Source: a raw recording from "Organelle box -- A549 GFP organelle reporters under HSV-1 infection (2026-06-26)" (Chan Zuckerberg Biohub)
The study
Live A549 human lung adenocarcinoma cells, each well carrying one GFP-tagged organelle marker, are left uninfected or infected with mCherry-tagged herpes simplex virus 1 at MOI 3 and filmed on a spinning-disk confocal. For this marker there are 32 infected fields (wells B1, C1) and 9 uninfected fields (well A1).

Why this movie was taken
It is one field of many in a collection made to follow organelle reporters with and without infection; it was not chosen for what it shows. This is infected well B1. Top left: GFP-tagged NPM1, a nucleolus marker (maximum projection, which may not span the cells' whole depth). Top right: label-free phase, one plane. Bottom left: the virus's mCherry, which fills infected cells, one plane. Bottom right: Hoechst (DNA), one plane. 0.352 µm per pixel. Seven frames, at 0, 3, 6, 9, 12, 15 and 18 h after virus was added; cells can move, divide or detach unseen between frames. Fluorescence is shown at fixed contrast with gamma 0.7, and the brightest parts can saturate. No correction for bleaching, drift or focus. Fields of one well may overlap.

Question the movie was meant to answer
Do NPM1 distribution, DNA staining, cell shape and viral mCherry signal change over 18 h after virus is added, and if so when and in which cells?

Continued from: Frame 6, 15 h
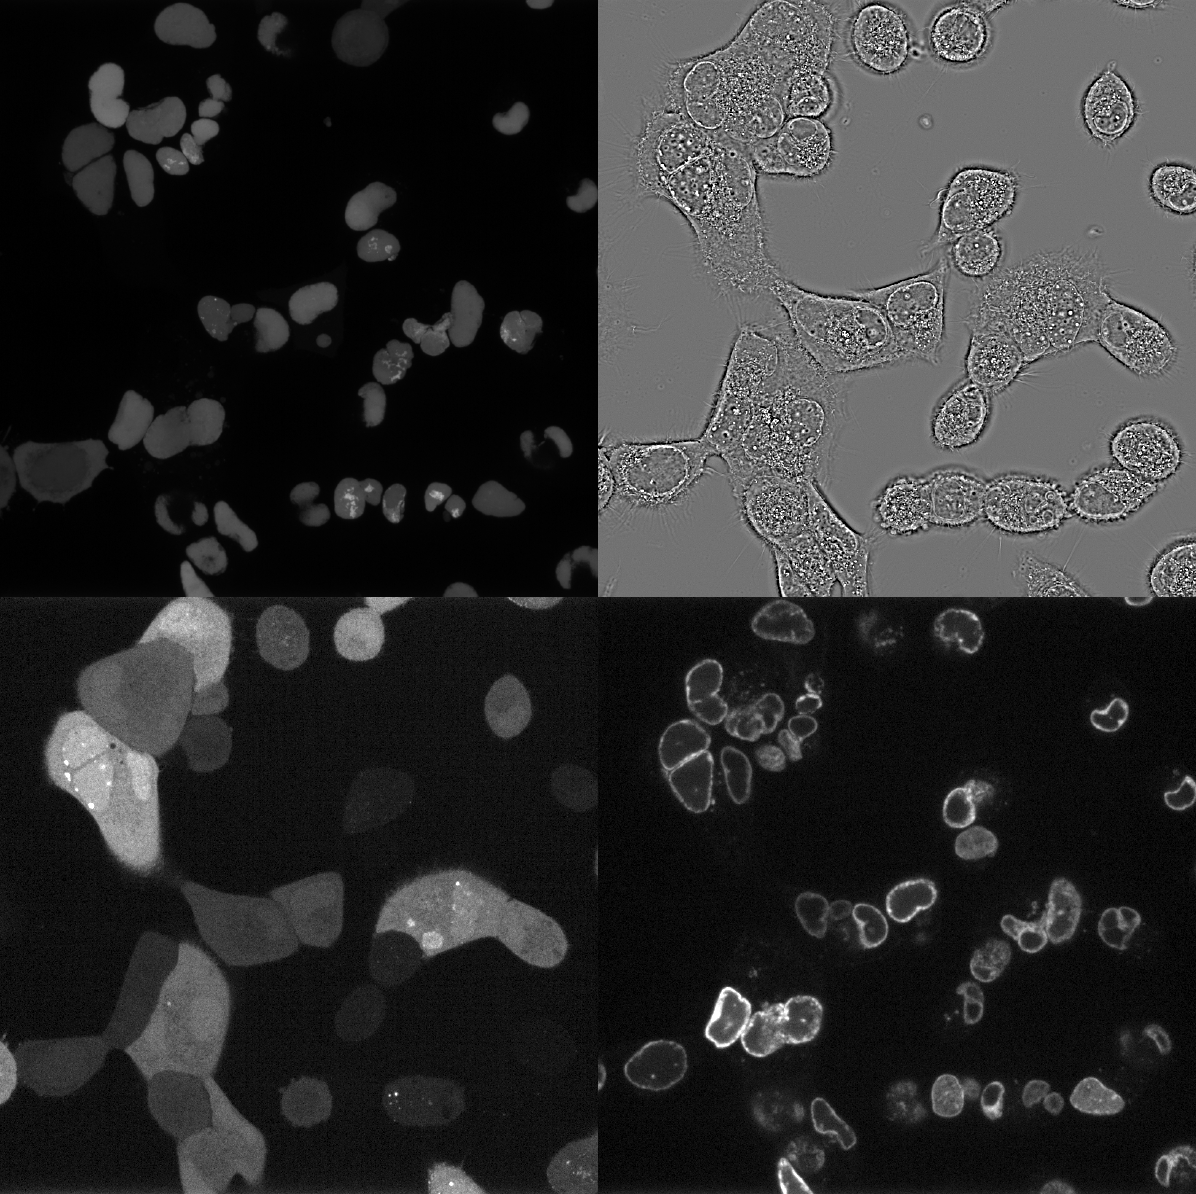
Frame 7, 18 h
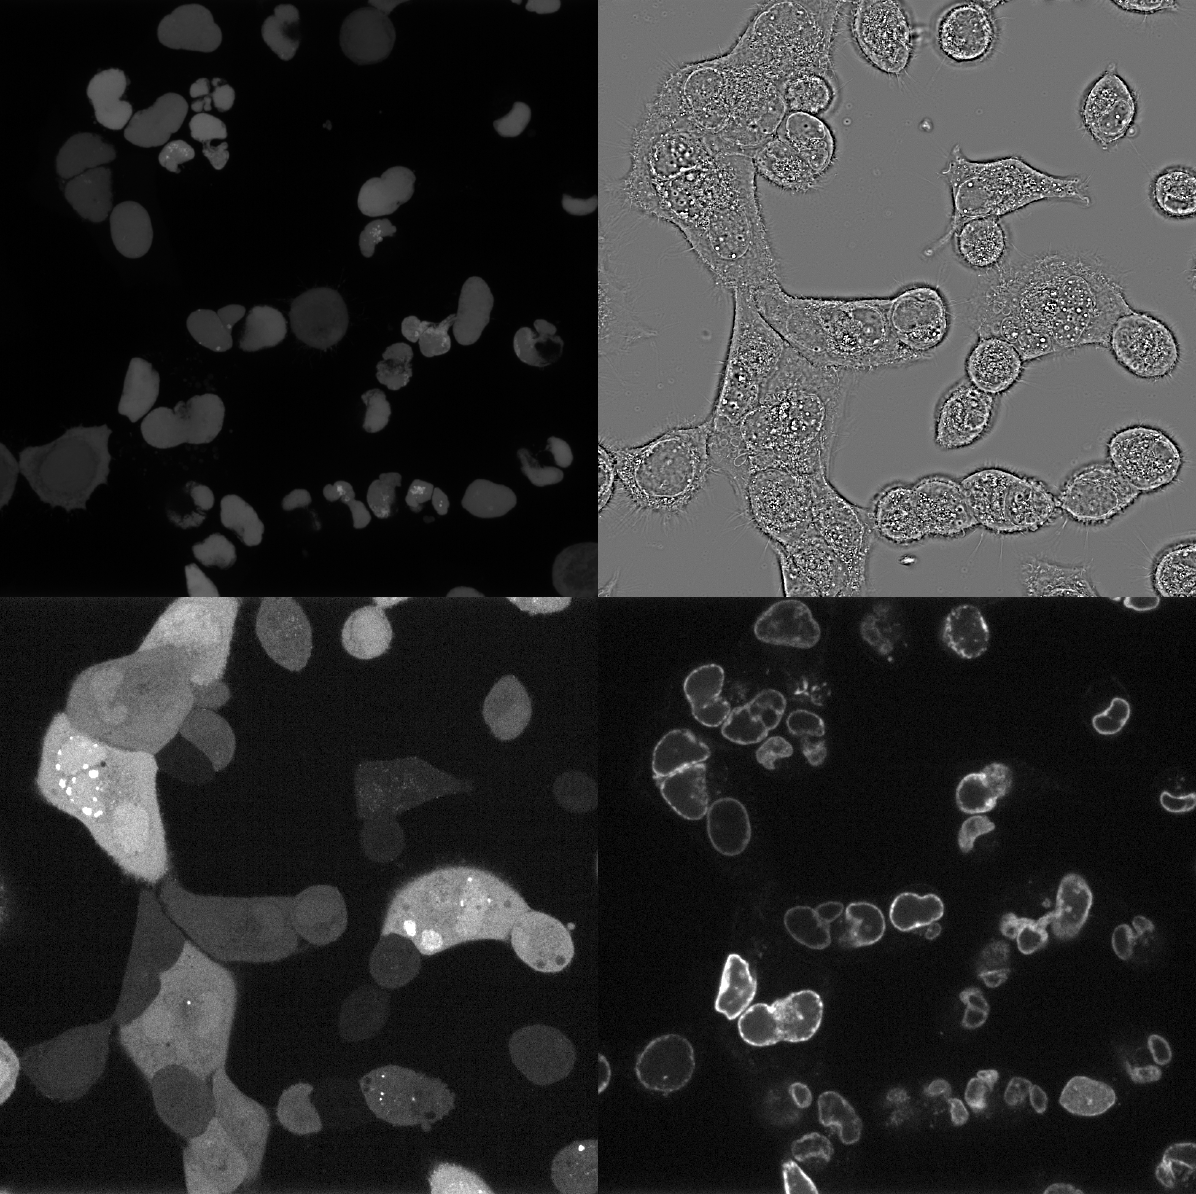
Late infection is now breaching nuclear compartmentation in more cells. The cell with a faint NPM1 haze at 15 h has rounded up, and NPM1 now fills it almost evenly although a Hoechst rim persists, which supports early leakage through a compromised envelope; in other work HSV-1 dilates nuclear pores and impairs the envelope (PMC6584977). A cell at the field's edge has likewise gone from a bright nuclear crescent to dim, cell-wide NPM1.

mCherry accumulations have grown in the two spotted cells. They overlie the paired nuclei in one, and small nuclear lobes plus some nearby cytoplasm in the other, so nuclear protein aggregates are plausible. The oval neighbour of the second has rounded into its own sharply bounded, vacuolated cell, as expected if the two were only in contact.

The reporter is still coming on in late cells: a rounded cell beside the row, barely above background at 15 h, is now clearly positive, and mCherry has about doubled in the two row cells that were dim, while several nuclei in the row are more broken up. The response is not simply retraction, since one dimly positive rounded cell has re-spread and extended a process.

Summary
HSV-1 replicates in the nucleus, where NPM1 normally exchanges between the nucleolar granular component and the nucleoplasm. At 0 h the cells are mostly flat and mCherry-negative, and many nuclei have bright NPM1 lobes. By 3 h, before any mCherry is visible, cells are retracting and blebbing and nucleoli are breaking up; uninfected fields imaged on the same schedule do neither. Faint mCherry appears in a few cells at 6 h, and some nuclei with or without it have Hoechst confined to a rim. By 9 h many cells are positive. From 12 to 18 h mCherry intensifies and reaches more cells, DNA-poor interiors become the main pattern, and NPM1 becomes largely diffuse, often filling those interiors. Total nuclear NPM1 signal falls to about 40% of its starting value, whereas it rises in uninfected fields. This fits expanding replication compartments, loss of nucleolar retention (which UL24 drives in other work, PMC3019417) and probably less NPM1 being made or kept, though neither viral DNA nor rRNA or protein synthesis is labelled. Some infected cells also release NPM1 into the cytoplasm. Responses stay asynchronous: some cells spread while others round up, and a few keep NPM1 bodies at 18 h.

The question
Largely answered at the level of the field. All four features change. Shape and NPM1 change by 3 h, Hoechst rims and the first faint mCherry appear at 6 h, and strong mCherry and more rims from 9 to 18 h. Nuclei with concentrated NPM1 fall from 78% to 19% here and from 82% and 91% to 12% and 16% in two other infected fields, but stay at 94–100% in three uninfected ones at 18 h, where cells also fill their gaps, divide and never show mCherry. The nucleolar loss and retraction therefore go with the infected wells, though one uninfected well cannot separate virus from inoculum or well effects. Followed cells best link infection to nuclear change: the paired nuclei (9–12 h) and the oval neighbour (12–15 h) lose NPM1 bodies as mCherry and Hoechst-dark areas increase. In a single mCherry-negative cell early change still cannot be assigned, because it may be infected but not yet expressing, and 3 h gaps with cell movement make many identities uncertain.

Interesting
1. NPM1 enters the cytoplasm of some infected cells while a Hoechst rim persists: the angular cell from 12 h and a rounded cell at 18 h. The nuclear envelope may leak, or active export may increase. Cytoplasmic NPM1 also occurs in uninfected fields, in mitotic and apparently just-divided cells and in one flat cell from 9 to 18 h, so it counts as infection-linked only together with mCherry and a rim. Confidence is high for the redistribution, low for its cause. Lamin and inert nuclear reporters, with export inhibition, could separate these.

2. Early onset did not predict high expression. The isolated cell was brightest at 6 h, yet by 18 h the brightest later cells were about three times brighter. Viral genome number or host state may set expression rate separately from onset. Confidence is moderate, because mCherry is one plane and cells differ in thickness. Denser volumetric imaging with genome counting would test this.

3. mCherry accumulations grow in two strongly positive cells from 12 to 18 h, mostly over the nuclei in one and partly outside them in the other. They could be protein aggregates or virus-related assemblies. Confidence that many are nuclear is moderate; their identity is unknown. Z-stacks, capsid and ICP8 staining, and photobleaching would help.

